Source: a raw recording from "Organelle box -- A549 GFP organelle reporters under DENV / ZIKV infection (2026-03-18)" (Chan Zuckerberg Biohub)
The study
Live A549 human lung adenocarcinoma cells, each well carrying one GFP-tagged organelle marker, are imaged in 3D every 6 hours on a spinning-disk confocal in two uninfected wells, a Dengue-virus well and a Zika-virus well.

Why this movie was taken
It is one field of many in a systematic collection, not chosen for what it shows, and may be uneventful. It comes from the Zika well (D1; 9 fields with this marker). Left panel: GFP-tagged MAP4, a microtubule marker, as a maximum projection that may not span the cells' whole depth, reduced in size, gamma 0.7, fixed contrast; the brightest parts can saturate. Right panel: label-free phase of the same field, one plane, reconstructed from brightfield. Scale 0.353 µm per pixel. Only 4 frames, at 0, 6, 12 and 18 h after the first; filming began a few hours after virus was added, dose not given. No channel reports which cells are infected. Cells can move, divide or detach unseen between frames. Bleaching, drift and focus are not corrected. Fields of one well may overlap and are not independent replicates.

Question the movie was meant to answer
Do the MAP4 signal and the cells' number, shape and appearance in phase change over 18 h in a Zika-exposed well, and if so, how?

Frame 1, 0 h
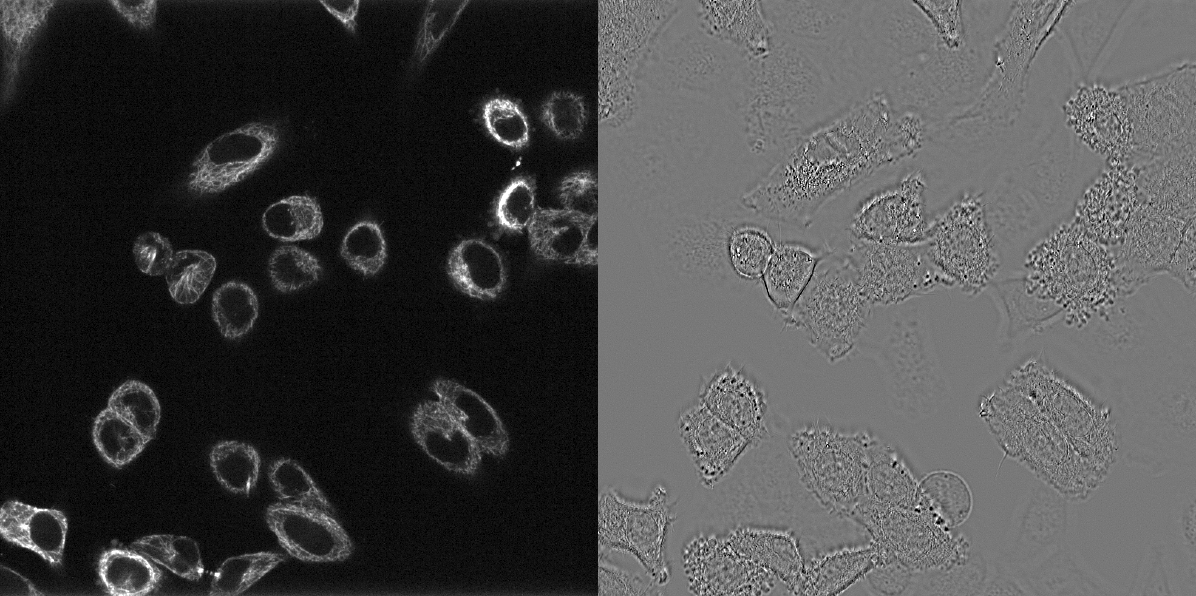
These are A549 lung epithelial cells, whose microtubules normally grow outward from near the nucleus, carry vesicles and organelles, and are rebuilt into a spindle at each division. MAP4 binds along microtubules and stabilises them, so GFP-MAP4 traces the polymer network. Zika virus replicates on remodelled ER membranes beside the nucleus; in other cell types, microtubules and intermediate filaments rearrange into a cage around these factories within about 20 h [PMC11891074]. The experiment asks whether such remodelling, or cell rounding and loss, appears over 18 h.

Now, a few hours after virus was added, most cells look like intact interphase cells. MAP4 marks fine filaments around dark, MAP4-excluding nuclei, and phase shows spread, granular cell bodies. These extend well beyond many of the MAP4 rings, probably because the projection misses the thin, flat cell margins. Some cells have denser MAP4 on one side of the nucleus, which fits an ordinary organising centre as well as early viral remodelling. Brightness varies between cells, probably mainly with expression level.

Bright MAP4 spots between two neighbouring pairs suggest midbodies left by recent division. A small sphere with short parallel microtubule bundles touches a small, taut-edged cell whose microtubules fan from one focus; they may be new daughters, though their shapes differ and stress rounding is possible. A smooth blister about 21 µm across, without MAP4 filaments, bulges at the edge of the lower group, probably a large bleb or a dead or untagged cell. So at least one abnormal-looking body is already here. Nothing identifies infected cells.

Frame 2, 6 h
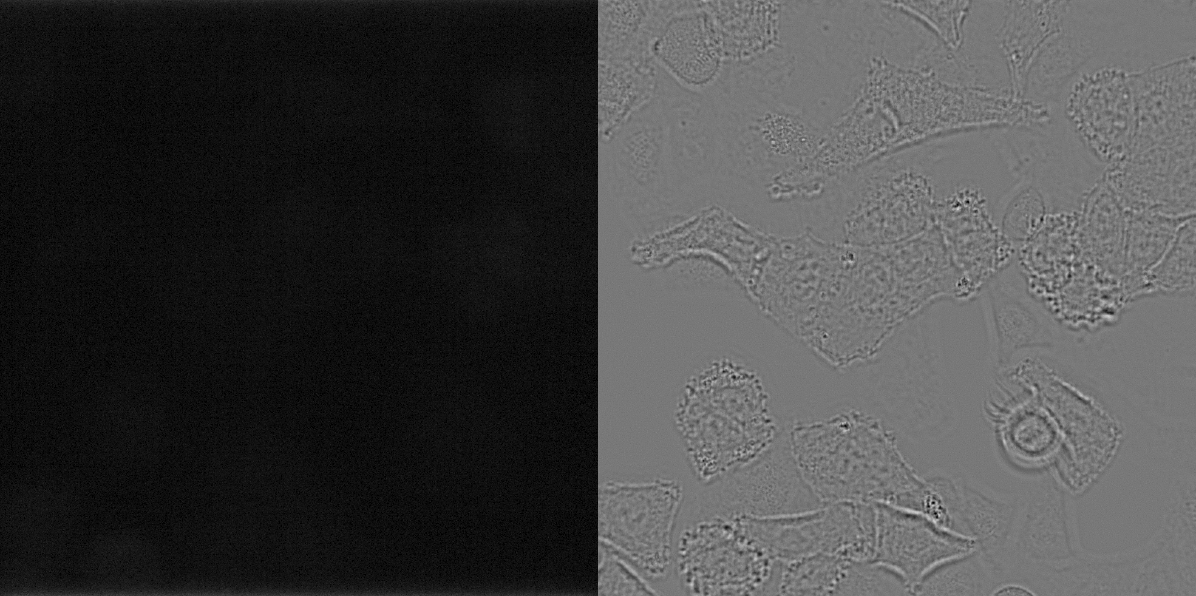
The cells have survived these 6 h and stayed largely attached and spread, so the near-total disappearance of MAP4 almost certainly does not mean their microtubules were lost. Every cell, bright or dim, goes dark together, leaving a faint haze that still lies over the cells, and phase loses its fine texture too; other fields of this well keep readable filaments. The fluorescence stack most likely missed this field's focal depth. Complete microtubule disassembly would not by itself remove the signal, since unbound GFP-MAP4 would still fill the cytoplasm. This time point therefore says nothing about viral remodelling of microtubules.

Phase shows ordinary epithelial behaviour. The large elongated cell has stretched from about 70 to 100 µm along a taut edge, and its nucleus, recognisable by a fold, has moved about 20 µm toward the extending end, as in directed migration. The central cells form a more continuous group. One of the paired cells at lower right has rounded into a sphere about 19 µm across, with retraction fibres still anchoring it, beside its spread neighbour. It is probably entering mitosis, though without MAP4 to show a spindle, detachment or early death is possible. The two small touching cells are no longer recognisable; a spread, concave-edged cell nearby suggests respreading, but movement or detachment could also explain it.

The smooth blister at the lower group is no longer a clear dome, and a dense granular clump lies there, which fits collapse or loss of a bleb or dying cell. Other smooth, thin-outlined bodies have appeared beside the upper-left and right-hand groups.

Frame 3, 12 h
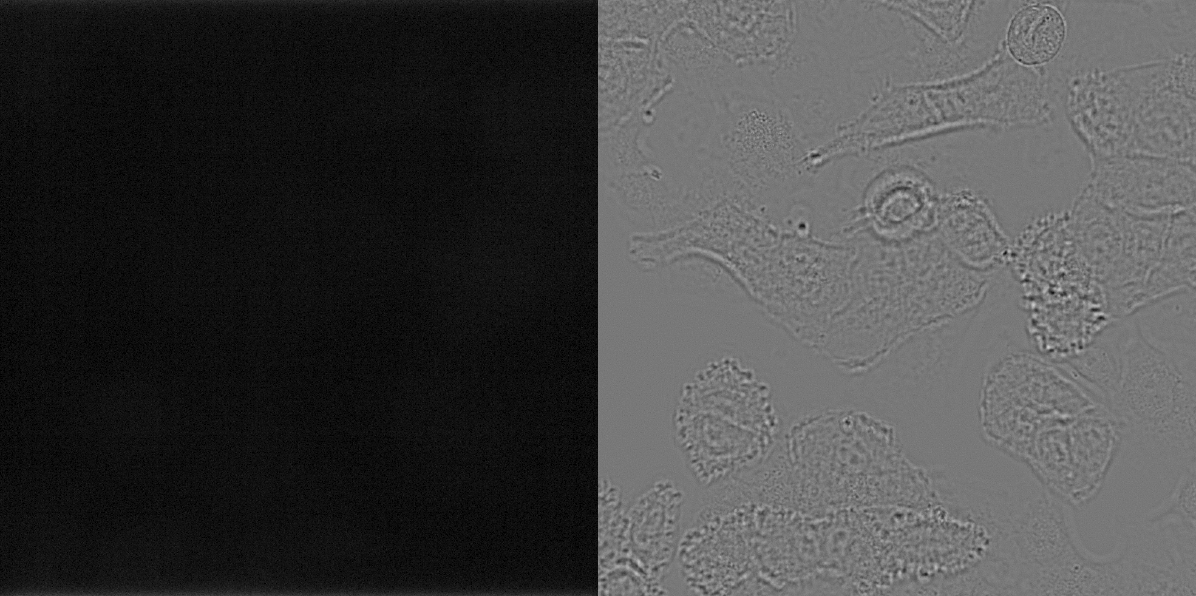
Cells round up and spread again while most of the sheet stays attached, which is compatible with a cycling epithelium and shows no general loss. At lower right, the sphere seen at 6 h is gone and flattened cells lie where it and its neighbour were. That argues that the rounded cell survived and respread rather than died, though the division itself went unseen. Its daughters cannot be counted, so rounding without division remains open.

A cell on the upper edge of the central group has now rounded, keeping retraction fibres. Mitosis is the likeliest reason, but the nested rings inside it can come from its blurred, strongly curved surface, so chromosomes cannot be recognised. A second, smoother sphere about 21 µm across sits at the broad end of the elongated cell; a curved band inside could be a metaphase plate or condensed material in a poorly attached or dying cell. The elongated cell has drawn in and narrowed its other end by about 16 µm, while its nucleus moved about as far toward the broad end, as a migrating cell does when its rear retracts. Along the bottom, cells that had concave, taut edges now form a compact cluster with a beaded margin.

MAP4 is still out of view in every cell while the cells stay attached, so spindles and any viral remodelling of microtubules remain untestable.

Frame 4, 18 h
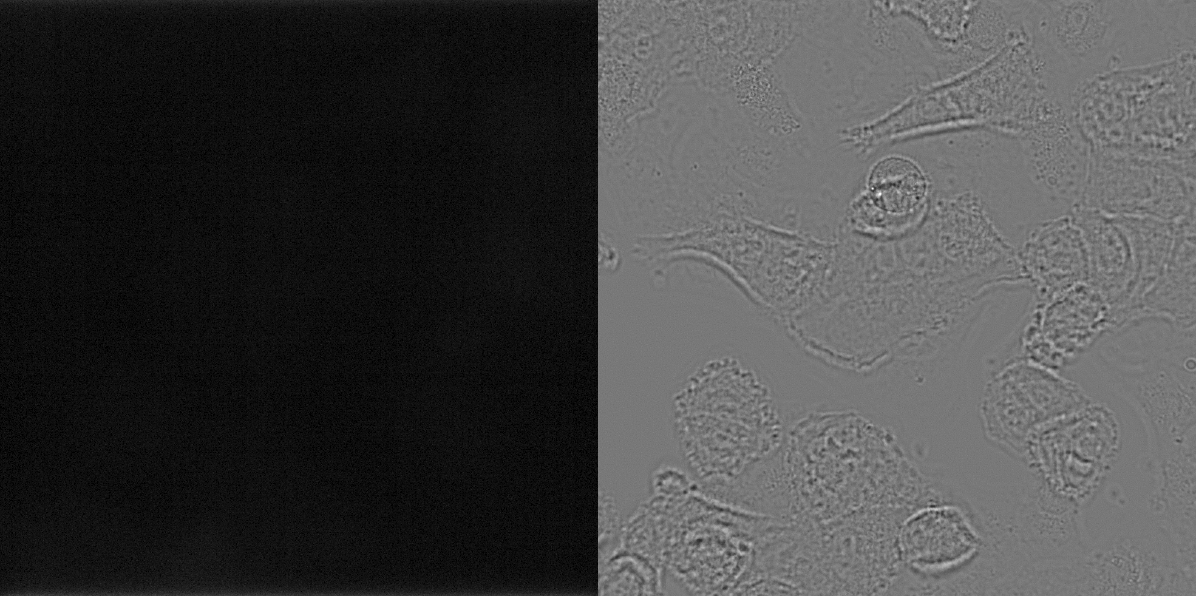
The cells remain mostly attached, but one site now looks as if it may hold a dying cell. At the upper edge of the central group, where a cell was rounded at 12 h, a smooth, sharply outlined bubble about 21 µm across overlies dense, clumped material. One reading is that the rounded cell is dying, with ballooning membrane and condensed contents. Another is that the equally large smooth sphere, now gone from beside the elongated cell about 70 µm away, has come loose and settled on the rounded cell. Death after failed mitosis is possible but less likely by default: even with a drug holding them in mitosis, fewer than a tenth of A549 cells died there [PMC3006339].

Elsewhere, the elongated cell has drawn in its narrow end by about another 15 µm and shortened to about 75 µm, so its rear keeps retracting. The bottom cluster has loosened, leaving one cell newly compact and rounded, either entering division or stressed; at the lower left, cells have piled together and a small knob protrudes. The dark, ruffled region beside the right-hand group has separated into a smoother oval cell and a smaller ruffled one, so it probably held two cells, one of which has compacted.

MAP4 remains unreadable, so microtubule remodelling was never tested after 0 h. Phase shows continued rearrangement without widespread loss; one possible death cannot be attributed to Zika without an infection marker, and smooth bodies were already present at 0 h.

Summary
A549 epithelial cells hold their shape and position through microtubules, actin and adhesions, and they rebuild their microtubules into a spindle to divide. At 0 h, a few hours after virus was added, MAP4 traces intact interphase networks around MAP4-excluding nuclei. Bright MAP4 spots between two pairs suggest midbodies from recent divisions. A smooth, MAP4-free blister about 21 µm across is already present at the edge of one group.

From 6 h onward MAP4 is lost from view in every cell at once. Most likely the fluorescence stack missed the cells: they stay spread and attached, faint haze still overlies them, phase blurs at the same time, and other fields of this well keep readable filaments.

Phase shows cells migrating, retracting and changing contacts. One cell of a pair is spherical at 6 h, and flattened cells occupy its place at 12 h, so it probably survived and respread, with or without dividing. The elongated cell stretches from about 70 to 100 µm by 6 h, then draws in its narrow end at 12 and 18 h as its nucleus moves toward the other end. A cell above the central group is rounded at 12 h; a bubble over dense material there at 18 h may be a dying cell. Another cell is compact and rounded near the bottom at 18 h. Most cells remain attached throughout.

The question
The movie answers this partly for phase and not at all for MAP4 change. MAP4 is readable only at 0 h; its disappearance at 6, 12 and 18 h affects all cells together and probably reflects focus, so it is not evidence of microtubule loss. In phase, cell shape changes at every interval through migration, spreading and rounding, with one possible death between 12 and 18 h. I see no widespread detachment or cytopathic change, though blur, overlapping thin cells and movement across the field edge prevent an exact count. Uninfected fields also contain spherical cells, some held by retraction fibres and showing short MAP4 foci like early spindles, so rounding is not specific to the Zika well. Nor does survival exclude infection: in another study, wild-type A549 cultures given low-dose Zika lost no confluency over 6 days [PMC7349056]. Without an infection marker, none of these changes can be assigned to Zika.

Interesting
1. The bubbled body at 18 h may be the cell rounded there at 12 h, now dying, or that cell with the loose, equally large sphere from 12 h resting on it. Identity and cause are uncertain (low confidence). Imaging every 5–10 minutes with DNA, caspase and viral-antigen markers, alongside uninfected wells, would test this.

2. At lower right, a spread pair contains a sphere at 6 h, yet only two main cell outlines are clear at 18 h, where a completed division would leave three cells. A daughter may have moved, detached or be overlapped, or the cell may have respread without dividing (low confidence). Frequent imaging with a nuclear marker would count the daughters.

3. One cell at the left of the central group keeps a concave, taut edge from 6 to 18 h while its neighbours rearrange. This suggests a contractile actin arc held between lasting adhesions (moderate confidence; the molecules are inferred). Actin and paxillin imaging, with laser cutting or myosin inhibition, would test it.

